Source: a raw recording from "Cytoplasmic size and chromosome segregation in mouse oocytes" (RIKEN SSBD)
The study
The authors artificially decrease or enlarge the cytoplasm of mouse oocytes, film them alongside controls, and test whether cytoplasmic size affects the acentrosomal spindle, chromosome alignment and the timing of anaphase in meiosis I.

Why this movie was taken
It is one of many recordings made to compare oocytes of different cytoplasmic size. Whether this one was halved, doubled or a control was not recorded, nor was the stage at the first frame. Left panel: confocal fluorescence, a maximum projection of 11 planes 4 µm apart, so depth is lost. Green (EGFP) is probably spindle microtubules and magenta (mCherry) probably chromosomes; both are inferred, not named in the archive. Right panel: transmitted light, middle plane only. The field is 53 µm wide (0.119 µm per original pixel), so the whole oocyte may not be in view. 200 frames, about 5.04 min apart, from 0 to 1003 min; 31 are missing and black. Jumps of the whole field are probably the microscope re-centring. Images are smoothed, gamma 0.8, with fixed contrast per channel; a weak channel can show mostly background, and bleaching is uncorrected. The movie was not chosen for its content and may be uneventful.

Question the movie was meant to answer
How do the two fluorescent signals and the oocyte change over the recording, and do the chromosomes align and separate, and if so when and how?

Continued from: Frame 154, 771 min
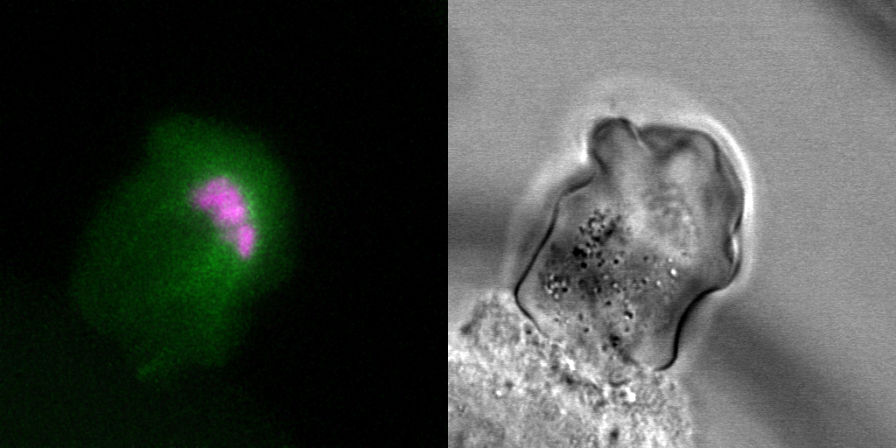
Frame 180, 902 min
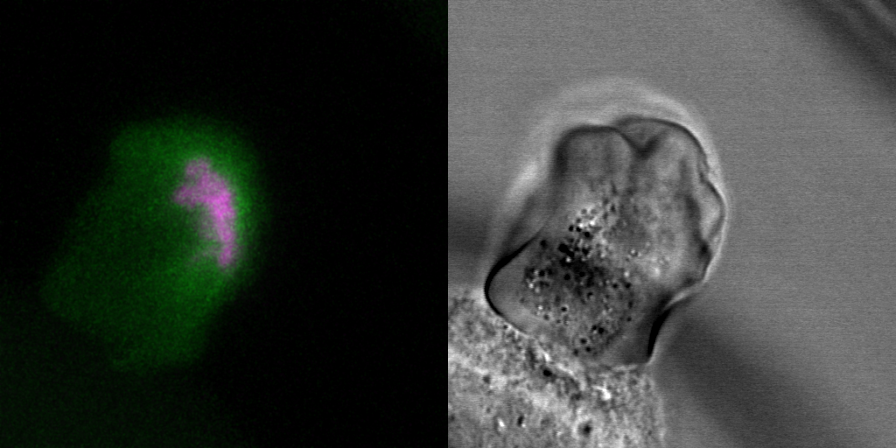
The polar body does not divide while its chromosome set loosens and its cortex slowly refolds. The wedge described at 771 min lengthens by about 3 µm by 902 min, and from 827-837 min its broader end grows ragged, with small protrusions. The set covers about 40% more area while its mean signal falls by about 30%, so its total signal hardly changes. Bleaching alone would not do that; slight decondensation or lost cohesion among chromosomes is the better reading, with tilt still able to contribute. No two sets separate and no rounded nucleus forms. Probable microtubules remain a bright crescent around the chromosomes with faint streaks beneath them, nearly as enriched over the cytoplasm as before, but without a bipolar spindle.

Between 791 and 837 min the narrow knob broadens into a lobe roughly 9 µm wide, bounded by a cleft that then persists. Cortical relaxation beside a retained fold would explain this, though rotation could too. Dark granules remain concentrated on the oocyte-facing side.

The rod at the boundary fades from about 837 min and is barely discernible at 902 min, so this last microtubule remnant near the bridge is probably disassembling, bleaching or turning. Abscission remains unproven, and the oocyte's own spindle is still out of view.

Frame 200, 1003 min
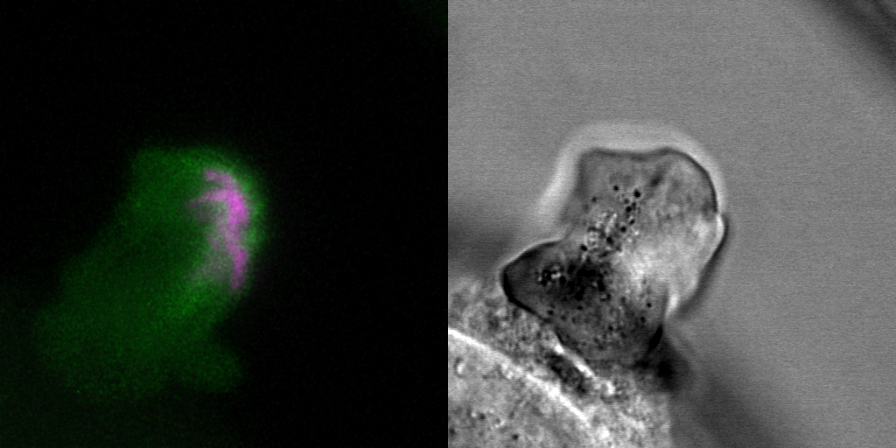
The polar body keeps remodelling its cortex but does not divide, and its chromosomes stay loosened but unenclosed to the end of the recording. The apical cleft I called persistent shallows from about 937 min and leaves an internal fold, while a waist deepens between clear cap and granular base, mostly after 968 min. Dark granules extend into the cap beside the fold. From about 983 min a small bulge filled with reporter-bearing cytoplasm appears beside the oocyte boundary. Uneven cortical contraction pushing cytoplasm into weaker regions could explain this, though rotation may contribute.

The chromosome set remains a curved band about 14 µm long with a brighter spine, and keeps fraying into finger-like projections pointing inward. Its area stays slightly larger than at 902 min and its mean signal falls a little further. The projections could be chromosome arms or loosened chromosomes; no second set separates and no nucleus forms. Probable microtubules persist as a crescent around the set, with streaks running from its oocyte-facing end at about 953-1003 min, but not as a spindle.

The oocyte therefore aligned and separated its chromosomes in anaphase I, beginning between 444 and 449 min. Meiosis II alignment, accurate segregation and abscission remain unresolved, and its size class is only narrowed by the cortical arc, which argues against a very small cell.

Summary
Without centrosomes, this mouse oocyte builds a spindle around its chromosomes, then divides them unequally between itself and a polar body. The germinal vesicle is intact at 30 min and breaks down by 40 min, and the nucleolus is gone by 45-50 min, probably through Cdk1 activation. Probable microtubules rise sharply between 60 and 81 min, and the bivalents spread over the resulting mass. The mass elongates to about 36 µm by 207 min while bivalents stay scattered, then gathers them into a rough belt by 338 min. The last visible outlier joins a compact plate by 418 min. Anaphase I begins between 444 and 449 min. The sets are about 32 µm apart by 469 min, and two cortical bulges resolve into one by 479 min. The furrow narrows the midzone steadily, to about 3.3 µm at 519 min. From 524 to 549 min the oocyte's chromosomes disperse without forming a nucleus and a new microtubule mass assembles, consistent with prometaphase II. That mass moves out of view by 610 min. The polar body then keeps a microtubule-rich crescent and an unenclosed chromosome set that slowly loosens, while its cortex remodels to 1003 min.

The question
The movie answers partly. The chromosomes do align: a rough belt at 338 min loosens, an edge-on belt with one outlier forms by 413 min, and the outlier joins by 418 min. The plate lasts until 444 min, except for one dim body that moves poleward just before anaphase. The sets separate between 444 and 449 min, just under 7 h after germinal vesicle breakdown, and 469 min shows them capping a bent spindle. The early poleward body merges with one set by 459 min, and the body between the sets at 449 min has gone by 454 min, so no lasting laggard is seen; whether segregation was accurate cannot be judged in projection. Probable microtubule signal changes from haze to mass, to anaphase spindle, then to two halves with different fates. Abscission and meiosis II alignment are not shown. The exposed cortex has a radius of about 32-47 µm before anaphase, against about 28 µm in a clearly small oocyte of the same dataset, so this cell is probably not of that small class. A control and an enlarged oocyte cannot be told apart, and one recording cannot test the effect of cytoplasmic size.

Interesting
1. The oocyte raises a bulge near each chromosome set (454-474 min), then keeps one as the spindle swings about 40° (479 min). In mouse anaphase II, furrow ingression and Ran/Cdc42-dependent cortical attraction make a parallel spindle unstable, and the protrusion over the retained set collapses (PMC8448345). The bulges and swing are clear; the same mechanism in this first division is a guess. Imaging actin and myosin, disturbing the Ran gradient and inhibiting RhoA or myosin locally would test it.

2. The half-spindles diverge: the oocyte's half is replaced by a new mass by 549 min, while the polar body keeps a non-bipolar array around its chromosomes to the end. The chromosomes spread from 771 min with little change in total signal, which favours loosening over bleaching. Another oocyte in the dataset also keeps unenclosed polar-body chromosomes beside a new oocyte spindle, so this is not unique. The polar body may lack factors for rebuilding a spindle, or may simply lose Cdk1 activity slowly; Cdk1 reporters and photoactivated tubulin in each compartment would help.

3. One dim chromosome body leaves the plate between 438 and 444 min, before the sets part. It could be a bivalent that lost two-sided attachment or a prematurely separated chromosome. Confidence in the movement is good, in its identity low. Kinetochore labels and full 3D tracking at shorter intervals would identify it, and comparing halved, control and doubled oocytes would show whether cytoplasmic size changes its frequency.

